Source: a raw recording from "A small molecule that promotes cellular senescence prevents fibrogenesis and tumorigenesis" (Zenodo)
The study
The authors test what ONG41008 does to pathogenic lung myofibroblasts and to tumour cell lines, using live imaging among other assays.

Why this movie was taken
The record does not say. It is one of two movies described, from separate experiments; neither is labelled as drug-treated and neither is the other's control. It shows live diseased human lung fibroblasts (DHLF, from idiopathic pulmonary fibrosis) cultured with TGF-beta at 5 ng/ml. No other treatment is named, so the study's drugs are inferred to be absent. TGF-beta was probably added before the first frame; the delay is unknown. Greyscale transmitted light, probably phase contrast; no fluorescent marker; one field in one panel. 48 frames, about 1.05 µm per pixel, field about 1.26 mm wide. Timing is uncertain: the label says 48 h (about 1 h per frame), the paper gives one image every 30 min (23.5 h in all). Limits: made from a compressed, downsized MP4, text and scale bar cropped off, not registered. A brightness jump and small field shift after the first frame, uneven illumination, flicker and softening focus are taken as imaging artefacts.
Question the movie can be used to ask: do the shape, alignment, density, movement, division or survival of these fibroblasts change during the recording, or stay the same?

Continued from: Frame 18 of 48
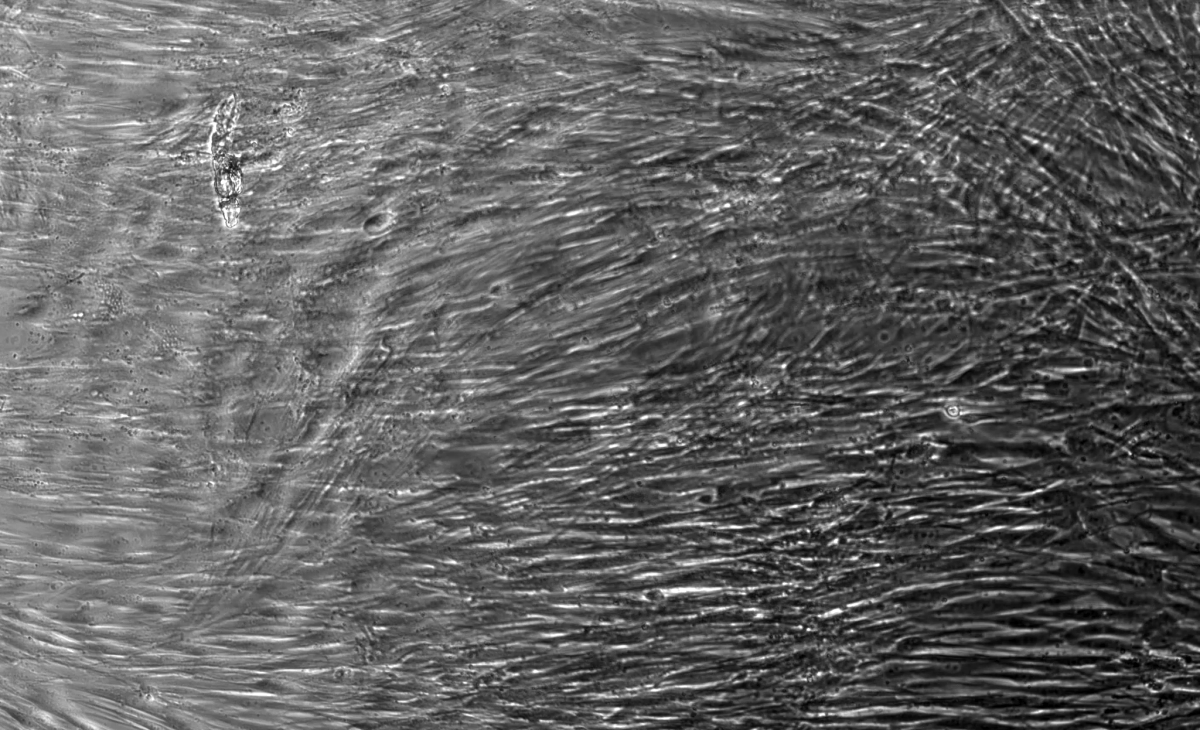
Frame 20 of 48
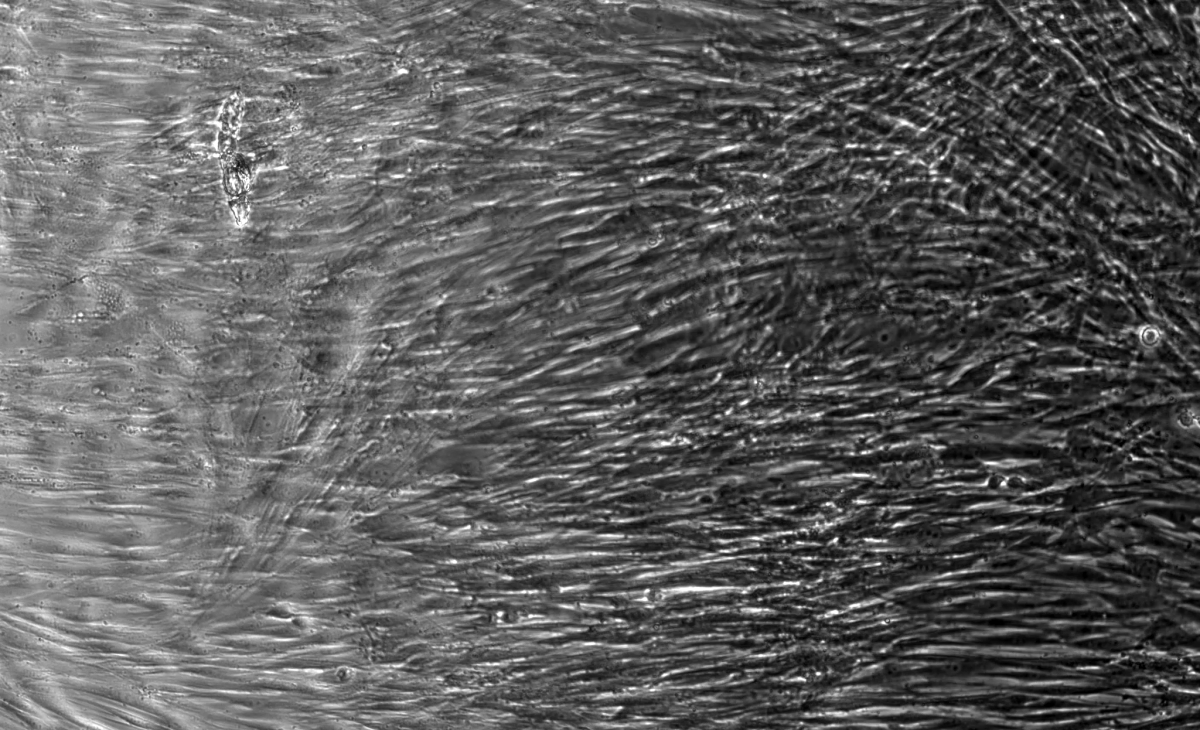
Some fibroblasts in the sheet are probably dividing, and this interval gives the best evidence so far. A refractile round cell appears among the right-hand lanes, and one frame later two bodies lie there, about 20 µm apart along their neighbours' axis. Another, below the steep bundle, thickens from a slender lens, rounds, and is then replaced by two small, lens-shaped bodies that already look flatter. Two daughters separating in place and re-adhering would explain both. Death by fragmentation is less likely, though respreading is not yet complete. A third cell, just below that pair, also rounds from a slender lens but flattens again within one frame without a visible pair.

The oval body near the bundle's upper end stays put, becomes more refractile and irregular, then disappears without a clear pair. It had come from a lane cell, so it could have divided unresolved, respread or detached; mitotic rounding can pass within a frame or two. The newly ringed body near the right edge could be a loosely settled cell or a rounded resident, since rings show only that it stands above the plane of focus.

The lanes and crossing cells keep their order, so the sheet accommodates these events without opening or contracting.

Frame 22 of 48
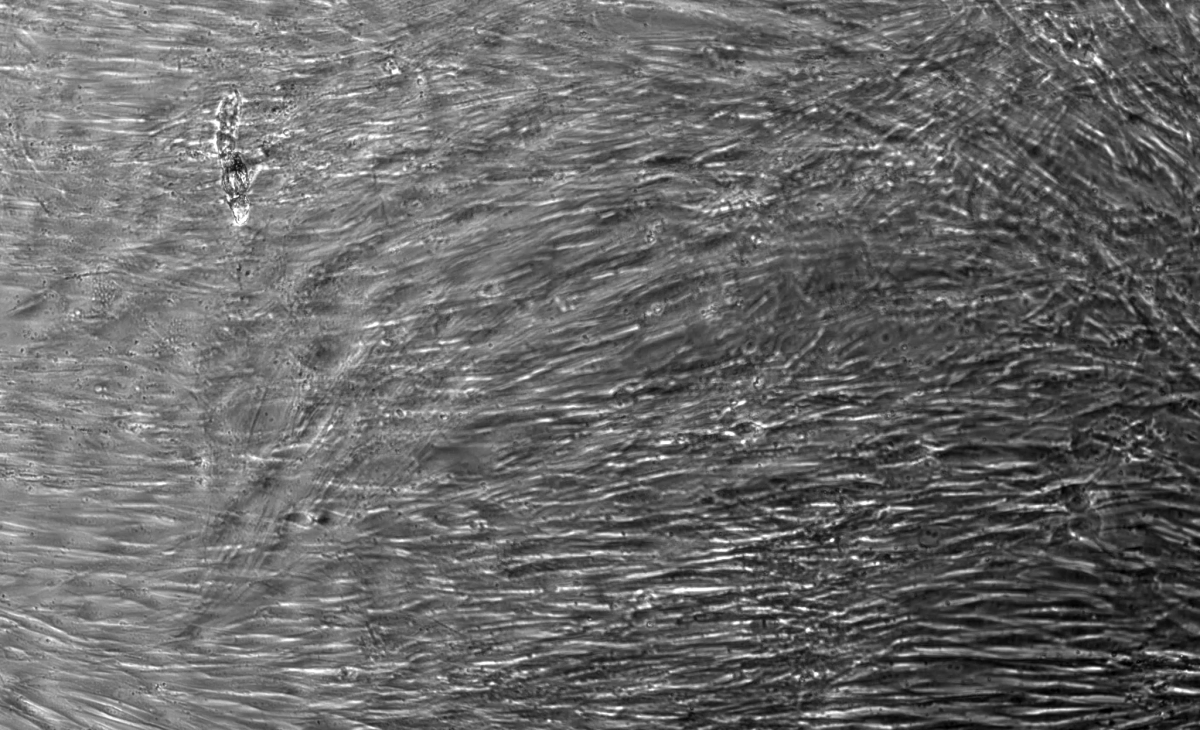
Fibroblasts probably keep dividing one by one within the intact sheet. Beside the lower part of the steep bundle, a cell shortens into a refractile body with tapering ends, and one frame later two dark-centred bodies lie there end to end, roughly 30 µm apart along the neighbouring lanes. This resembles the two pairs in the last note, and those are both gone after one frame, leaving slender cells and no obvious debris or gap. Daughters that re-adhere and flatten would explain that, although neither can be traced to a particular cell.

Two more bodies round up among the central and lower lanes and disappear by the next frame without a clear pair. The central one was a lens-shaped cell one frame earlier, so it belongs to the sheet. The ringed bodies at the right edge have also gone, one leaving slender outlines where it lay, so it too could have been a resident cell.

The main lanes persist, but slow sorting is now measurable at their borders. In the crossing domain, cells lying across the prevailing oblique direction have fallen from about a quarter of the area near the start to under a tenth, and steep alignment around the bundle has dropped similarly. Contrast varies between frames, but this trend exceeds that variation.

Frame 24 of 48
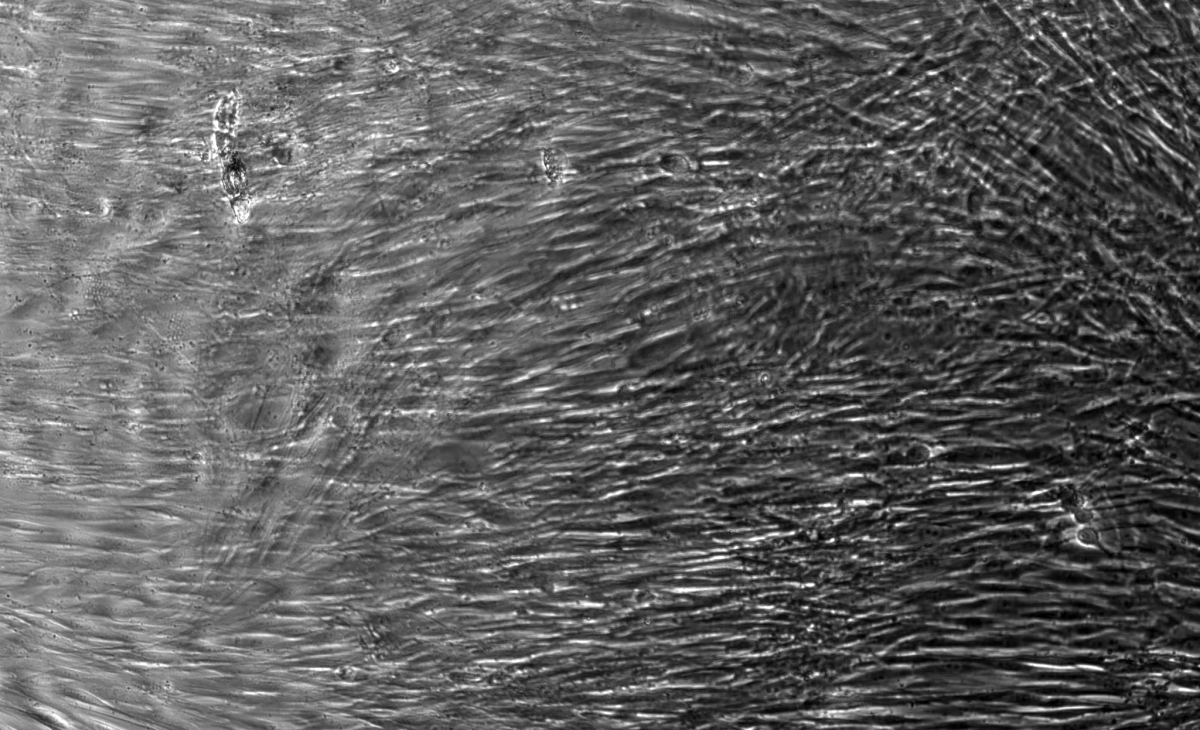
Individual fibroblasts keep changing shape and probably dividing within a sheet that holds its main axis. The probable daughter pair beside the lower steep bundle has nearly gone after one frame, leaving slender outlines and no obvious debris or gap. That fits another pair re-adhering and flattening, although I cannot trace either cell.

Near the right edge, where an oval outline already lay, a refractile-rimmed body about 25-30 µm across forms, and one frame later two smaller bodies lie there about 20 µm apart. A resident cell has probably divided, this time across the lanes. Just above it, a darker disc persists undivided. In the lower-right lanes, an oval, dark-centred body emerges gradually beside a bright junction, so a resident cell is probably thickening. In the upper lanes, a dark body gives way to a granular, refractile one, which could mean blebbing and death as easily as mitosis.

The crossing cells are distinct again, but more of them now share one oblique direction than at the start, so the slow sorting continues. The steep bundle also looks fainter, and fewer cells there lie steeply, although focus and overlying cells could contribute.

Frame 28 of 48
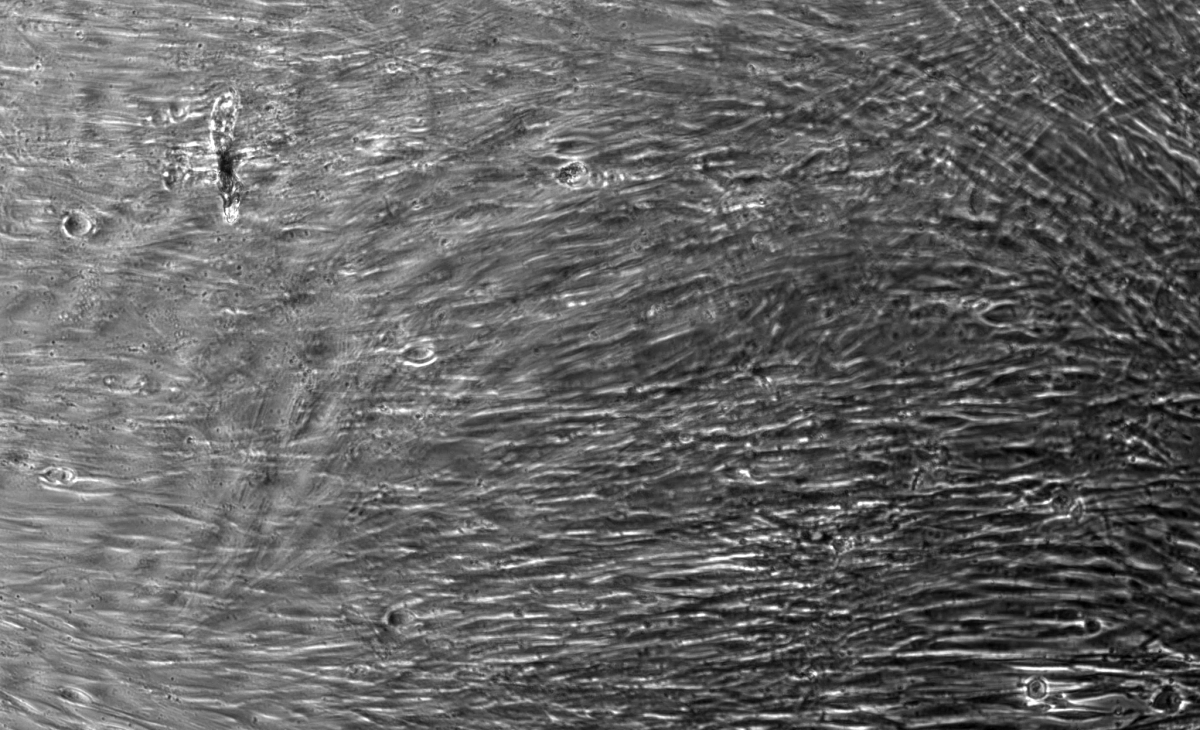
Cells keep rounding up one after another in several parts of the sheet, and at least three probably divide. On the steep bundle, a round refractile cell is replaced one frame later by two smaller bodies side by side, which then flatten out of view. A cell in the lanes to the right of the bundle's upper end rounds, then gives way to two elongated bodies along its neighbours' axis. In the lower-right lanes, a round cell with both ends still drawn out along its lane becomes two bodies about 20 µm apart one frame later. All fit mitosis followed by re-adhesion, a process lasting only a frame or two here.

That last pair ends a brief row of four, because two neighbours beside it round up in the same frame. They were attached, tapering cells just before, so the row is a local burst of rounding, not drifting debris.

The granular body in the upper lanes behaves differently: it persists for all four intervals without forming daughters, which favours a dying cell over mitosis. About nine rounded bodies are now scattered through the field, but such snapshots cannot establish a rising division rate.

The main lanes persist through this turnover, while the crossing domain has changed: cells lying across its prevailing direction are now almost gone.

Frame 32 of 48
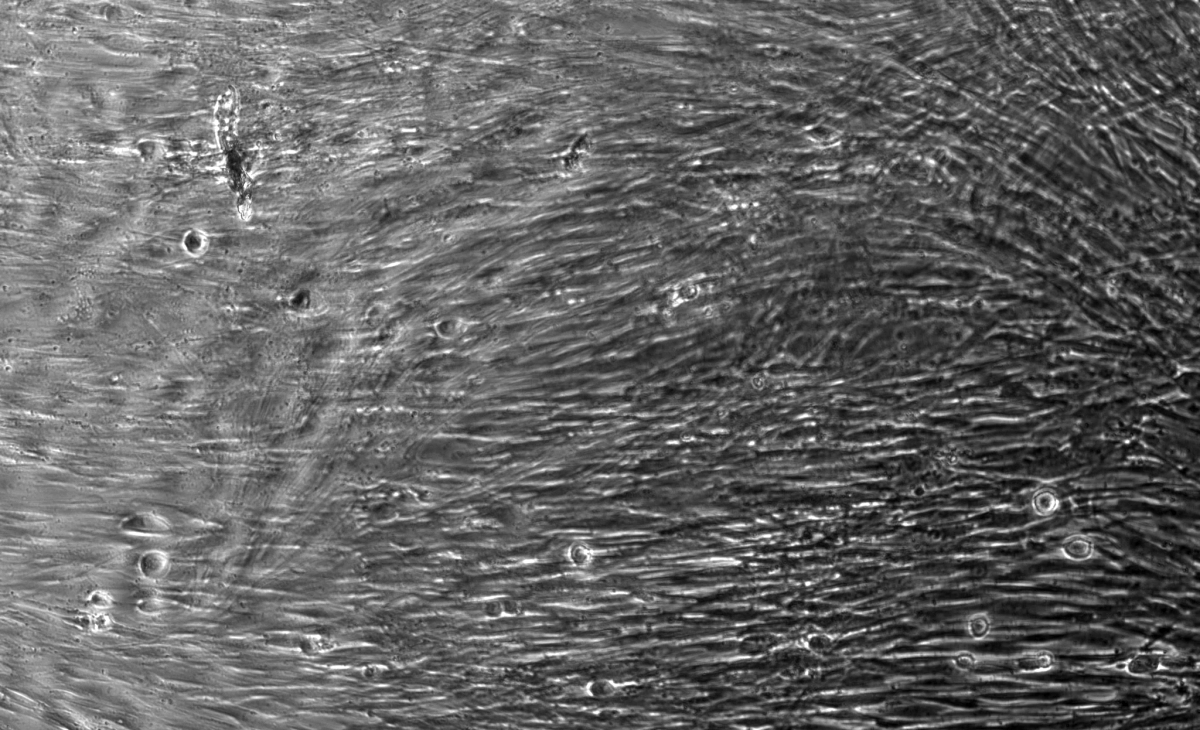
Many more cells round up within the still-aligned sheet. Roughly 18 compact bodies are visible now, against about nine four frames earlier, mostly added over the last two intervals. More cells may be entering mitosis together, but death, shedding or settling would also raise the count.

Division is most likely in two places. Toward the left edge, a cell stays round for two frames, then gives way to two broad bodies side by side that flatten within one frame. To the right of the lower steep bundle, a slender cell becomes two touching refractile bodies, and these too are slender outlines one frame later. To the left of the bundle's lower end, a rounded pair is followed by small, granular bodies, perhaps blebbing daughters or dying fragments. One body in the right-hand lanes rounds further over all four intervals without dividing, which suggests delayed mitosis, detachment or a loose cell.

In the upper lanes, a neighbour beside the granular body swells, rounds and flattens again within two frames. The granular body itself stays, then breaks into dark, irregular remains, so it was probably dying all along.

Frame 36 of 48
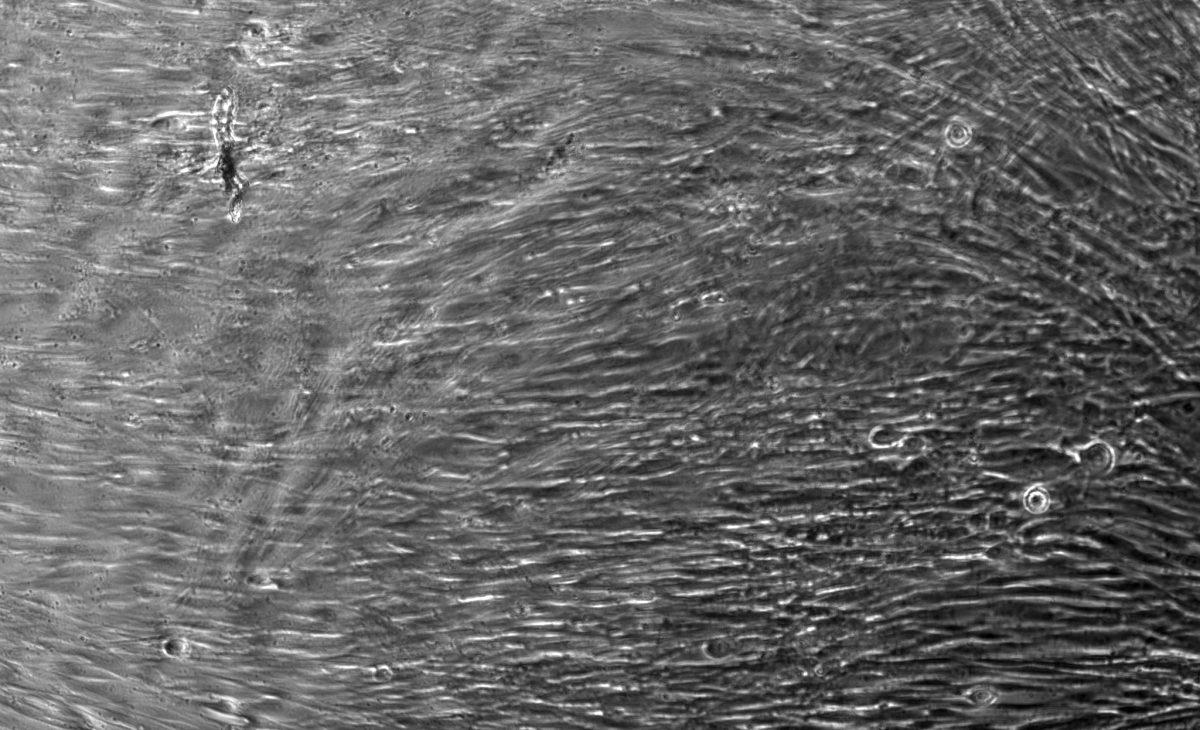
The wave of cell rounding ends largely in division, while the sheet stays aligned. One frame after the peak of roughly 18 bodies, about 14 sites still hold compact bodies, and at five of them two bodies now lie side by side where a single rounded or lens-shaped cell had been. Three of these pairs lie along their lanes and two across them. All five are gone or reduced to flattened dark outlines one frame later, without gaps, as daughters re-adhering would be. Other bodies vanish without a visible pair, so respreading, unresolved division or drift remain possible for them, and only a few compact bodies are left. So many divisions in one frame suggest that part of the population was in step, but they give no cause.

The persistent rounded body in the right-hand lanes keeps its concentric rings and barely moves. After so many frames without daughters, mitotic arrest, death or loose attachment is likelier than normal division. The granular body in the upper lanes shrinks to scattered dark specks, favouring a disintegrating cell or remnant.

Above the ringed body, hooked, strongly refractile outlines form over the last two frames, one around a brief dark disc. Cells there may be rounding, curling or partly detaching, but any loss of attachment is local.

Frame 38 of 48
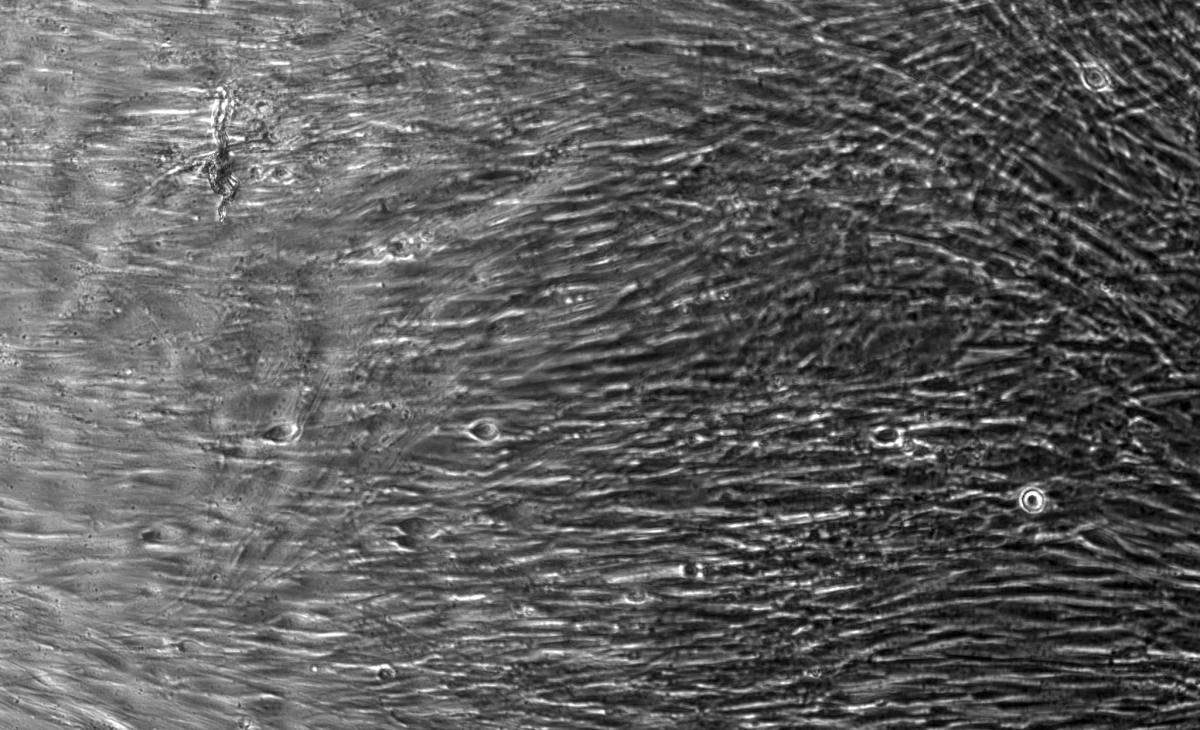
Cells continue to round up and divide one at a time within the sheet, and the local detachment I suggested at the hooked outlines now looks less likely. One outline stays in its lane and closes over both intervals into a dark-centred oval about 25 µm long, with small bodies beside it. A resident cell rounding up would fit, for mitosis or death. The other disappears within one frame and leaves no gap.

Two ringed bodies, about 17 µm apart, appear near the crossing cells and vanish one frame later. A slender cell there had already swollen into a lens, so they are probably its daughters. A second pair forms and flattens in the same way above the tethered granular patch, where another cell had been thickening.

In the latest interval, lens-shaped bodies with tapering ends form beside the steep bundle and in the lanes to its right. Their tapered ends lie along the neighbours' axis, favouring attached cells drawing in.

The persistent ringed body still produces no daughters. The main lanes keep their order, but almost nothing around the bundle now lies steeply. Its cells have turned, or lane-parallel cells have spread over them; softer focus alone would not remove the steep direction.

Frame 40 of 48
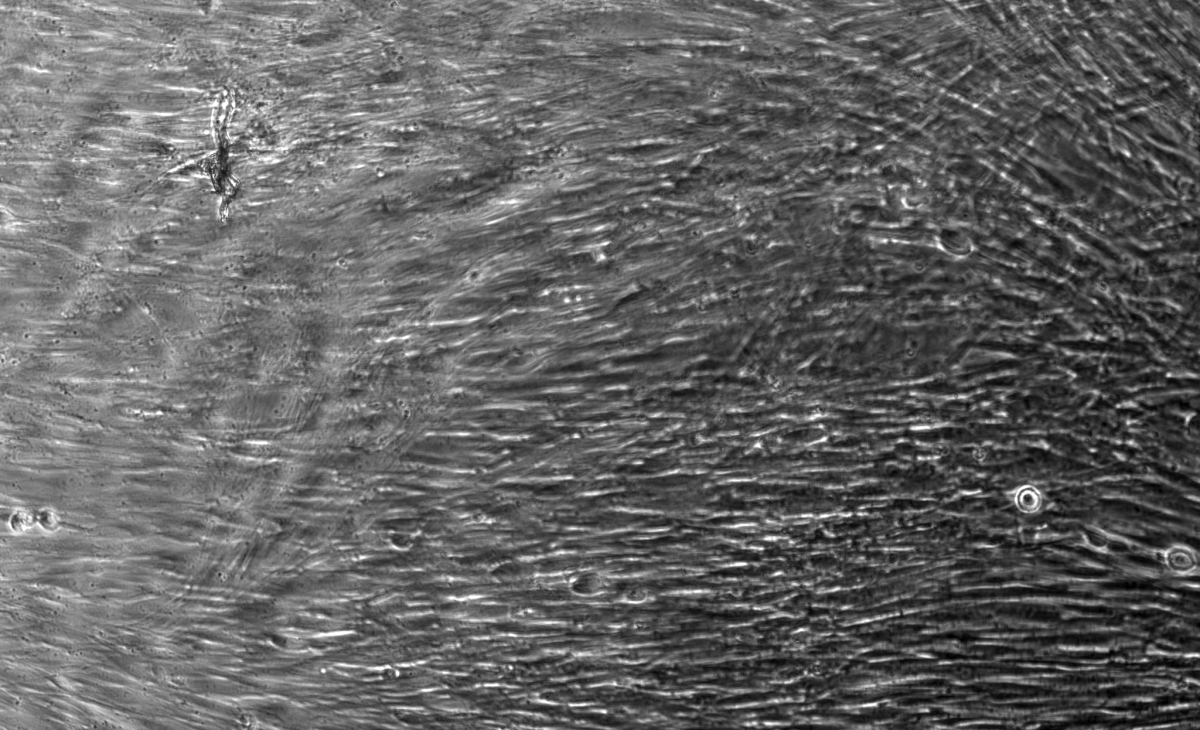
At least three fibroblasts probably divide. At the left edge, a cell draws into a lens-shaped, refractile body with tapering ends, then gives way to two round bodies about 28 µm apart along the lanes. The tapered cell noted in the lanes to the right of the steep bundle does the same: two smaller bodies lie end to end in its place after one frame, and they are slender outlines one frame later. On the right, beyond the persistent ringed body, a lens-shaped cell rounds into a second ringed body, and one frame later two flattened, dark lenses lie there. A preceding mother in each place favours mitosis over loose bodies. The left-edge daughters have not yet respread.

The tapered cell beside the steep bundle thins without a visible pair, and the closing oval in the right-hand lanes also disappears. Respreading, unresolved division and detachment all remain possible, but no matching gaps open. New ovals form in the central lower lanes and beside the crossing domain.

The persistent ringed body still produces no daughters. Another ringed body appears close to the right edge, where a spindle-shaped cell lay before, so it too probably comes from the sheet. The main lanes persist, so cell rounding remains local and the sheet does not retract.

